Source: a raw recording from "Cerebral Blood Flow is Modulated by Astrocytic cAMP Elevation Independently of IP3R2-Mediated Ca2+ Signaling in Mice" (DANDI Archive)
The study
Astrocytes wrap the brain's blood vessels. The authors ask whether a rise in astrocyte cAMP changes vessel diameter, and whether that needs calcium release through the IP3 receptor type 2. They use bPAC, a bacterial enzyme that makes cAMP under blue light, expressed in mouse cortical astrocytes.

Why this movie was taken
It is one of many recordings, from the comparison group for the bPAC mice. The mouse is a male C57BL/6J, about 10 weeks old, under ketamine-xylazine; whether it got a control virus is not stated. Somatosensory cortex is seen from above by one-photon macroscope (560 nm excitation, 5 frames per s). Albumin-mScarlet labels blood plasma, so surface vessels are bright. Left: fluorescence. Right: smoothed change from the first 18 s, -5% (black) to +5% (white), mid-grey none; bright lines along both walls mean widening, dark lines narrowing, one of each movement. The clip runs 0 to 119.2 s, 150 frames 0.8 s apart, each averaging 4 raw frames. A 25 ms blue pulse is expected at about 19 s but is not stored in the file. Sideways shifts were corrected and broad brightness changes divided out; slow, even vessel brightening can come from background bleaching. It is an excerpt, and no scale is recorded.

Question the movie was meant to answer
In a control mouse, do the surface vessels change in width or brightness around the light pulse, and if so when and where?

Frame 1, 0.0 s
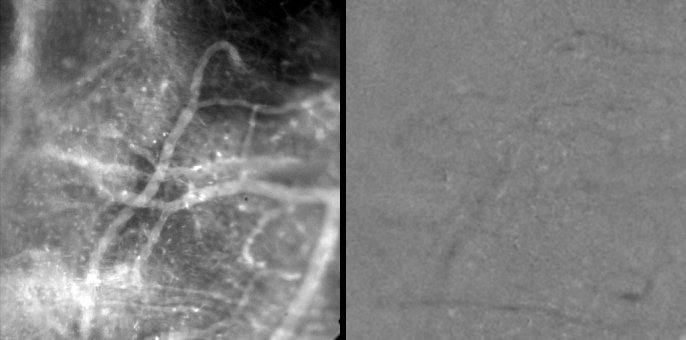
The pial vessels on the surface of somatosensory cortex are carrying plasma filled with albumin-mScarlet, so the dye marks the lumen rather than the wall. The slender, even-calibred vessel that runs obliquely, hooks over at its upper end and passes across its neighbours is probably an artery. The broader trunks toward the edges are probably veins, though shape alone cannot settle this. Smooth muscle around arteries sets their diameter and so the local blood flow. Below the surface, astrocyte endfeet wrap penetrating vessels and can release signals that relax or constrict that muscle.

The study asks whether astrocyte cAMP is one of those signals. This comparison mouse should lack bPAC, so the blue pulse expected near 19 s should not raise astrocyte cAMP. It tests what light alone, anaesthesia and spontaneous vasomotion can do.

At the start the bed is close to its own baseline, with the change map almost uniformly neutral. Faint dark traces lie along the lower oblique vessel, the bend of its hook and a few thin vessels below, so these hold slightly less labelled plasma, or are slightly narrower, than their 18 s average. Such small departures probably reflect resting vasomotion or slight residual motion; no stimulus has been given.

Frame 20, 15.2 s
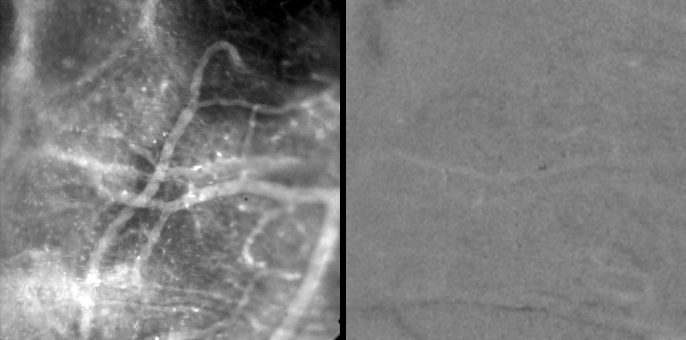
The small vessels already refill in bursts before any pulse, so the resting bed is far from still. At 2.4 s a curved tributary, and the side of the upper trunk that it joins, hold extra plasma; by 8 s the same stream is darker than baseline, so probably richer in red cells. At 10.4 s a loop of thin vessels beside the probable artery, and a path continuing beyond the artery's hook, brighten sharply. The loop's far tip and lower limb follow at 11.2 s, and the burst is over by 12.0 s. A bright front that moves along connected branches without dark partners fits a short slug of plasma better than tissue movement.

The artery is darker than baseline along much of its course at 2.4 s and slightly brighter at 12.8 s. Its fitted width swings by about 1% either way, which fits weak vasomotion; in other anaesthetised mice cerebral arterioles oscillate by about 3% of their radius while venules stay quieter (PMC10942987). Its paired bright and dark edges at 10.4 s are a tiny sideways shift instead.

By 15.2 s most of the bed is near neutral. No sustained widening or narrowing has appeared, so a light response must stand out from these spontaneous bursts.

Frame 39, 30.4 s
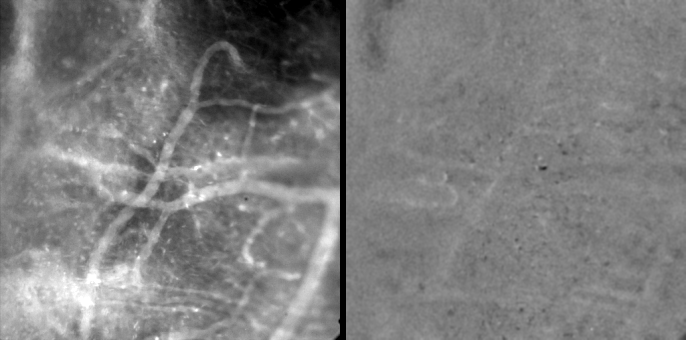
The upper of the two crossing trunks, a probable vein, carries first darker and then brighter blood around the expected pulse. From 16.0 to 17.6 s only a strip along one wall is dark, continuous with a curved tributary that joins there, so red-cell-richer blood is probably arriving from that branch before any pulse. The main darkening is separate. It is absent at 18.4 s, present along both parts of the trunk at 19.2 s and deepest at 20.0 s, while the tributary is already turning bright. The trunk is bright by 22.4 s, peaks near 25.6 s together with the tributary, and is almost back at 30.4 s.

This onset falls within about a frame of the expected pulse, so timing alone does not rule out light. A vein changing this fast, with no arterial change before it, is hard to explain by relaxing arterial muscle. The band is single rather than paired at the walls, so a passing stretch of red-cell-rich and then plasma-rich blood is more likely.

The probable artery is no wider from 19 to 30 s than in the seconds just before, within about 1%. It therefore shows no clear version of the arteriolar dilation that longer blue-light exposures (100 ms pulses or trains) cause in mice without light-sensitive proteins (PMC5290324).

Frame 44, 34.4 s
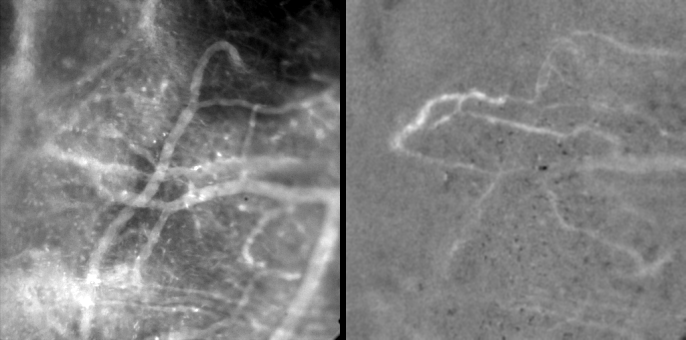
A connected set of small vessels fills with more labelled plasma, as a broad transient beginning about 14 s after the expected pulse. The network is quiet at 32.0 s, appears faintly along many branches by 32.8 s, and is still strengthening at 34.4 s. The path beyond the artery's hook and the near end of the loop's upper limb peak at 33.6 s; the limb's farther part peaks at 34.4 s, as the lower limb fills. Plasma-rich blood therefore probably runs from the hook side along the upper limb toward the loop's tip. The upper trunk's right part and a lower right branch join in.

Most paths are single bright bands without dark partners, which argues against sideways motion and suggests more plasma and fewer red cells in the lumen. Widening of vessels too thin to resolve remains possible.

The same loop filled in the same order at 10.4 s, before the pulse, so a recurring spontaneous flow fluctuation explains this burst better than a delayed light response. The artery's fitted width rises by only about 1% at 34.4 s, within its pre-pulse swings.

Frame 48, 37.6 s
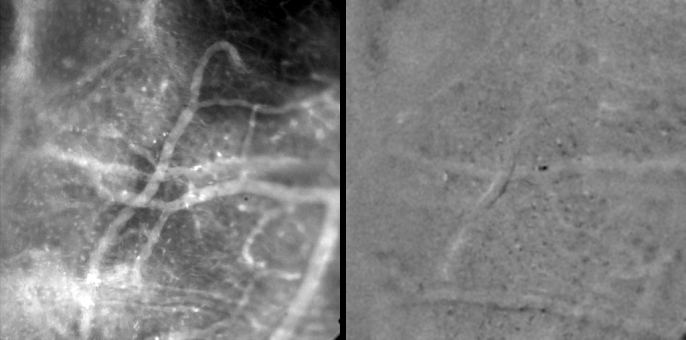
The small-vessel network clears its extra labelled plasma within about 2 s, so the whole transient lasts only about 4 s and leaves no lasting change in vessel width. The loop's tip peaks at 35.2 s, about 1.6 s after the near end of its upper limb. The path joining the loop's lower limb to the upper trunk, and the trunk's right part, are also bright then. By 36.8 s nearly all of this is gone. This progression fits a slug of plasma-rich, red-cell-poor blood draining through small tributaries into a vein, which puts the loop upstream of the trunk.

The artery's hook briefly shows faint paired lines at 34.4 to 35.2 s, but a thin filling vessel runs close beside it and may supply one of them. The artery's mean fitted width falls by about 1.5% between 35.2 and 37.6 s, a swing no larger than those before the pulse, so a tiny spontaneous dilation and recovery is possible. At 37.6 s the lower artery has one bright and one dark edge, as do thin vessels below it, so a slight tissue shift is likelier there. Neither is a sustained arterial response.

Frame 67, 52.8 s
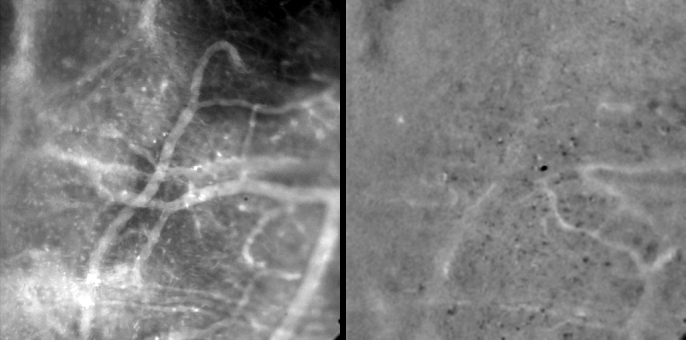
The small-vessel loop keeps receiving bursts of plasma-rich blood, while the artery shows one brief swell with no clear order between the two. A fainter round crosses the network at 40.0 to 42.4 s, with a separate path across the artery bright near 40.8 s, and subsides by 44.8 s. From 46.4 to 48.8 s the artery brightens along its length, including the hook and a side branch. Its mean fitted width is then about 1% above the seconds on either side while the large veins hardly change, so a very small spontaneous dilation is plausible.

The loop is already bright at 46.4 to 47.2 s, fades by 48.8 s, and refills sharply at 50.4 s, upper limb first and lower limb about 0.8 s later. At 52.8 s these are quiet, and thin branches joining the upper trunk and the large right-hand vein are brightest. Because the loop fills both with the artery and after it, one stretch of plasma passing from artery to veins is not shown.

Transients recurring every several seconds, before as well as after the expected pulse, fit spontaneous flow oscillation. The brightness that lingers in the artery is matched by a slow rise in the lower trunk and the right-hand vein, so background bleaching probably explains much of it.

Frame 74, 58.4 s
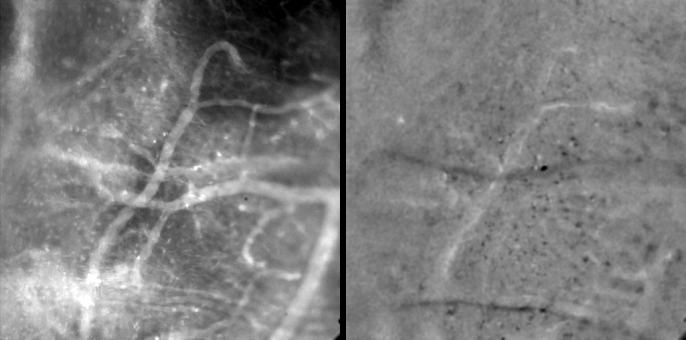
Separate venous territories now swing in opposite directions, as plasma-rich blood clears from some vessels and blood probably richer in red cells fills others. The thin branches joining the upper trunk and the right-hand vein stay bright to 54.4 s, fade by 56.0 s and are nearly gone at 56.8 s. At 53.6 s their plasma-rich blood keeps to the wall of the trunk where they enter, as expected if tributary streams run side by side in a vein before mixing. A slender lower vessel, slightly bright at 53.6 s, is dark by 56.0 s and stays so. The upper trunk darkens along most of its length only at 58.4 s. This staggered timing argues against a whole-field focus or brightness change. With no pulse due, the trunk's darkening resembles its episode near 20 s, which makes that one look less like a light response.

The artery and its side branch brighten from 53.6 to 58.4 s, mostly as a diffuse band, while the artery's fitted width stays level. This continues a slow rise present since the start and shared by the lower trunk and right-hand vein, so background bleaching is the likeliest main cause; a small plasma change could add to it.

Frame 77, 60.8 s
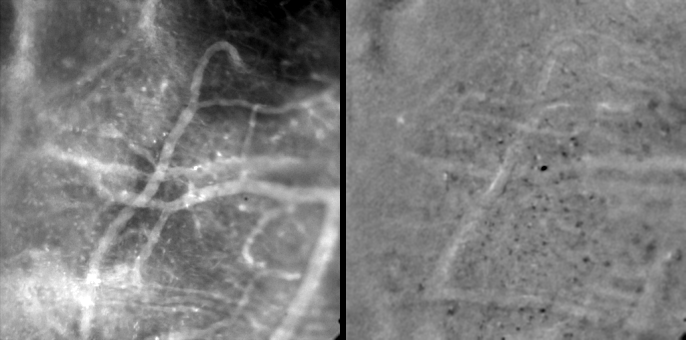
The upper trunk repeats its dark-to-bright reversal with no light pulse due, so its episode near 20 s looks even more like spontaneous flow variation. Its lumen is darkest at 59.2 s, somewhat deeper than at 20.0 s, and the dark band now also runs along the right part. It returns near baseline at 60.0 s, and its right part is bright by 60.8 s. Plasma-rich blood probably replaces blood richer in red cells there. The trunk itself has not moved measurably, so the dark strip beside the bright band is more likely tissue background fading slowly.

The slender lower vessel eases at 59.2 s, while the trunk is still at its darkest, but is below baseline again from 60.0 s, so the territories fluctuate separately. A fine branching path below the lower trunk brightens at 59.2 s and fades by 60.0 s.

The artery stays brighter than baseline, with only slight dimming of its side branch. Its mean fitted width dips by about 1% at 60.0 s, within its earlier swings. A dark edge beside the bright mid-segment from 60.0 s suggests slight local displacement of the artery.

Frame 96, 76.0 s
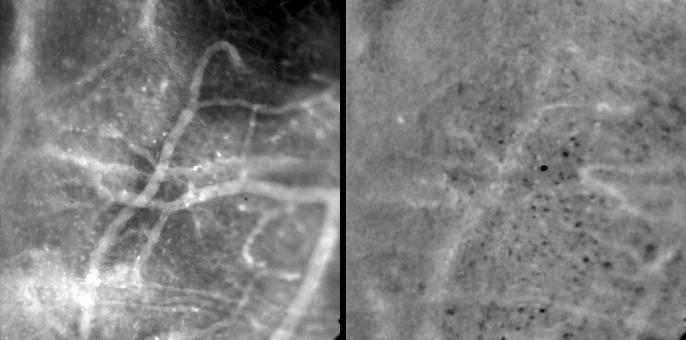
The small venous tributaries keep taking turns filling with plasma-rich blood, while the probable artery stays brighter than baseline. The upper trunk's right part is bright to 63.2 s and fades by 65.6 s, as the loop fills briefly at 64.8 to 65.6 s. The trunk brightens again by 71.2 s, together with a fine branch below it that is already faint at 68.8 s. That branch's far end and the right-hand vein's fork are bright at 73.6 s, and the branch fills sharply at 74.4 s. By 76.0 s two thin paths meeting at the trunk are brightest, and their blood keeps to one side of the trunk's lumen. Separate streams side by side are expected where tributaries converge on a vein. This changing pattern, still going almost a minute after the expected pulse, fits ongoing redistribution of red cells and plasma.

The artery's brightness is broad and still rising slowly. The lower trunk, a probable vein, gains contrast at a similar pace, so fading tissue background probably accounts for most of the trend. The artery's side branch and a small twig on the opposite side strengthen somewhat from 71.2 to 73.6 s, which leaves room for a little extra plasma. The artery's fitted width is nearly level from 61.6 s, so no new dilation is shown.

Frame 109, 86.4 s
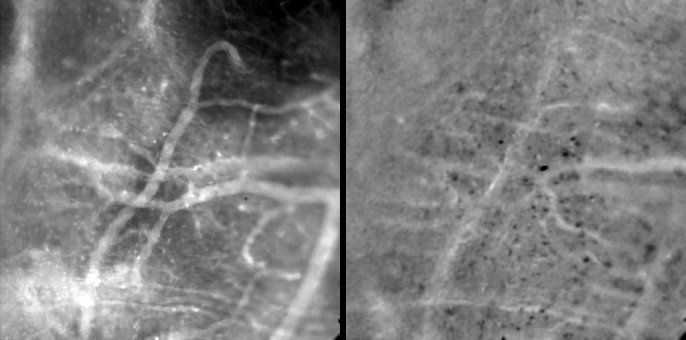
The probable upper vein keeps refilling with plasma-rich blood in pulses a few seconds apart, supplied by different tributaries in turn. The two thin paths that were bright at 76.0 s are quiet by 77.6 s, when the trunk's right part brightens. The loop and the path beyond the artery's hook fill again at 79.2 to 80.0 s, and the trunk's right part peaks just after, at 80.8 to 81.6 s, before sagging at 83.2 s. It returns at 84.8 s. By 86.4 s it is strongest, most of all on the side where a curved branch enters, and that branch has filled sharply. A short path beside the right-hand vein brightens separately at 77.6 s. Drainage from small branches with varying red-cell content would explain this alternation. The dark strip beneath the trunk deepens slowly and the trunk does not shift, so the strip is more likely fading tissue background than displacement.

The artery and its side branch stay brighter than baseline. A sharper streak near the crossing comes and goes on the artery, but it lacks a continuous partner on the opposite wall. The artery's fitted width varies by only about 1%, so its brightness is probably mostly background bleaching, with little dilation. Over a minute after the expected pulse, this looks like continuing spontaneous flow variation.

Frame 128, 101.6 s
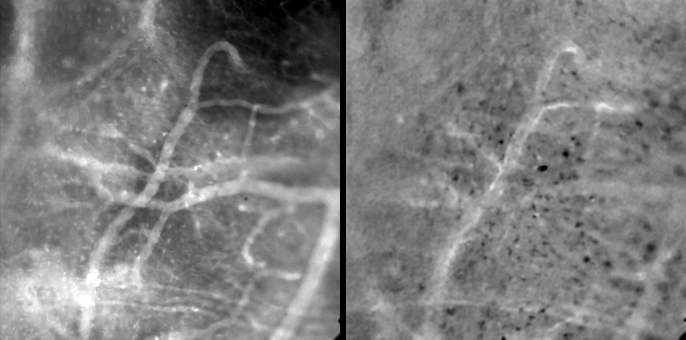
The small-vessel loop again fills with plasma-rich blood, repeating the burst near 34 s with no pulse due, so that earlier burst looks even less like a delayed light response. The order repeats too: the path beyond the hook and the upper limb peak at 88.0 s, and the loop's tip, lower limb and crossing path at 88.8 s, when the trunk also recovers from a slight dip. The loop is nearly neutral by 91.2 s and returns only faintly at 93.6 to 95.2 s. This supports drainage from loop to trunk, although the trunk's right part was already bright beforehand, so other tributaries feed it as well. That part brightens again at 99.2 s and is back at baseline at 101.6 s.

The artery then brightens as a connected tree: its trunk, hook, side branch and small opposite twigs are all stronger at 101.6 s than at 99.2 s. Bleaching is too slow for this step. The artery's fitted width also rises by about 2% on average over four segments while the two large veins keep theirs, so a small spontaneous dilation is likely. Other anaesthetised mice show arteriolar swings of this order (PMC10942987). It comes more than 80 s after the expected pulse.

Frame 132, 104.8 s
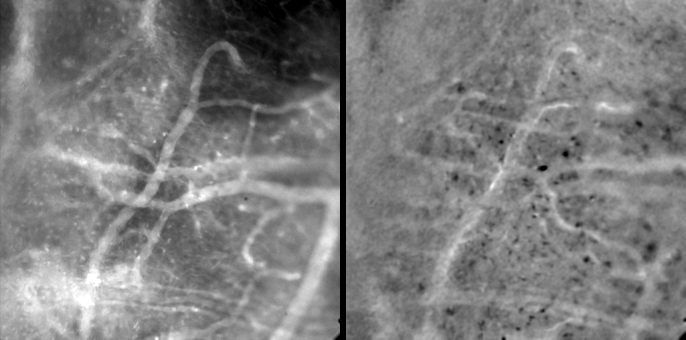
The small-vessel network starts another burst of plasma enrichment, about 85 s after the expected pulse, which adds to the case for recurring spontaneous flow variation. The upper trunk's right part brightens first, from about 103.2 s. A curved path running from near the vessel crossing to the fork of the right-hand vein is faint at 104.0 s and sharp along its length by 104.8 s, when the loop beside the artery also reappears. The curved path fills too evenly between frames to reveal flow direction, but its junctions with the trunk and the vein suggest a tributary. Its single bright band fits more plasma and fewer red cells in a poorly resolved vessel, though slight widening cannot be excluded. The trunk again leads the loop, so the loop is unlikely to be its only source.

The artery, hook and side branch stay brighter than baseline, with little further rise. The artery's fitted width also holds at about 2% above its level near 99 s, while the large veins keep theirs. The small dilation therefore probably lasts at least 4 s, and arterial smooth muscle is slightly relaxed as this venous burst begins. One such overlap does not show that the dilation causes the burst.

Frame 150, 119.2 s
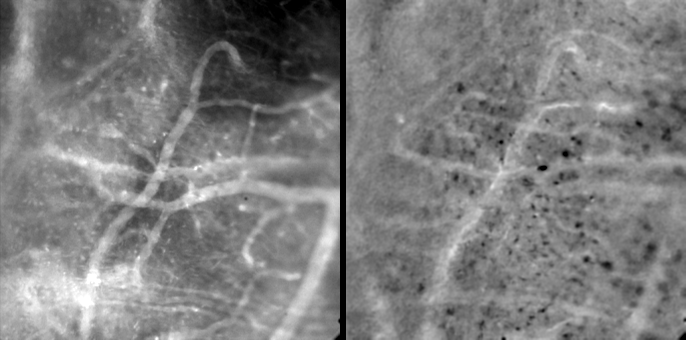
The bed ends the recording still fluctuating spontaneously. The path beyond the hook fills most strongly at 106.4 s, the loop's upper limb at 106.4 to 107.2 s, and its tip and lower limb at 108.0 s; all have largely faded by 109.6 s. The upper trunk brightens along both its left and right parts at 108.0 to 108.8 s, its strongest filling of the recording, dips at 110.4 s and refills by 112.0 s. This order fits plasma-rich blood draining from the loop into the trunk, although the trunk's right part was bright beforehand, so other tributaries must contribute.

The artery dims in its hook and upper segment at 109.6 to 112.0 s, then brightens with its side branch at 116.8 s and eases by 119.2 s. Its fitted width follows, falling by about 2% by 114.4 s and regaining it at 116.8 s while the large veins stay level. This second small dilation, about 15 s after the one near 101.6 s, fits slow vasomotion on top of the steady brightening from background bleaching.

This single trial shows no sustained calibre change tied to the expected pulse, and the venous bursts recur long afterward.

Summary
Arterial smooth muscle sets how much blood enters the cortical surface bed, and veins collect it from many small branches. Albumin-mScarlet marks plasma, so a lumen can brighten by widening or by carrying more plasma and fewer red cells.

The bed fluctuated from the start. A loop of thin vessels filled with plasma-rich blood at 10.4 s, before the expected pulse, and again near 33.6, 50.4, 64.8, 80.0, 88.0 and 106.4 s. The upper limb generally led and the loop's tip followed 0.8 to 1.6 s later, so the loop probably drains toward the upper trunk, a vein. That trunk went dark at 19.2 to 20.0 s, then bright with a peak near 25.6 s, and repeated this at 58.4 to 60.8 s. Different tributaries filled different sides of its lumen.

The probable artery brightened slowly and almost linearly from the beginning, as did the lower trunk and right-hand vein. This shared drift, also seen in other control recordings, mostly reflects background bleaching. On top of it the artery widened briefly by about 1 to 2% near 48, 102 and 117 s.

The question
Yes for brightness. The upper trunk's reversal began within about a frame of the expected pulse and had almost gone by 30.4 s; the small-vessel network followed at 32.8 to 36.8 s. Both patterns recurred without another expected pulse, and the network also burst before it, so spontaneous flow variation is the likelier cause. The trunk was brighter on average from 22 to 48 s than before the pulse, by more than the slow drift of the right-hand vein, and one trial cannot say why.

For width, the artery showed no change tied to the pulse: from 19 to 30 s it stayed within about 1% of its width just before. Its small dilations came later and reversed within seconds.

The movie answers partly: it shows when and where brightness changed and excludes a large arterial response, but a single trial without a stored pulse cannot exclude a small light effect.

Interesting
1. Plasma-rich blood from a curved tributary keeps to one wall of the upper trunk at 2.4, 53.6 and 75.2 s, while blood from the trunk's far end fills the rest at 20.0 and 59.2 s. Streams of different red-cell content probably run side by side in the vein. Fairly sure of the pattern, moderately of the cause; label red cells and plasma together and track line-scan flow.

2. The artery's width rises by about 2% near 101 and 116 s while large veins stay level. This is probably slow vasomotion. Moderate confidence, since the change is far below one pixel; measure diameter with two-photon imaging, with and without blocking smooth-muscle calcium entry, and repeat without the blue pulse.

3. Dark points appear between the vessels from about 20 s and keep multiplying. Most sit on spots that began bright and fade steadily, about 2.5 to 3% per 100 s, from the first seconds. Immobile fluorescent material, perhaps in meningeal or perivascular macrophages, is probably bleaching, whereas flowing plasma is renewed. Sure of the fading, unsure of the cells; interrupt excitation to check for recovery, image before dye injection and label macrophages with CD206.

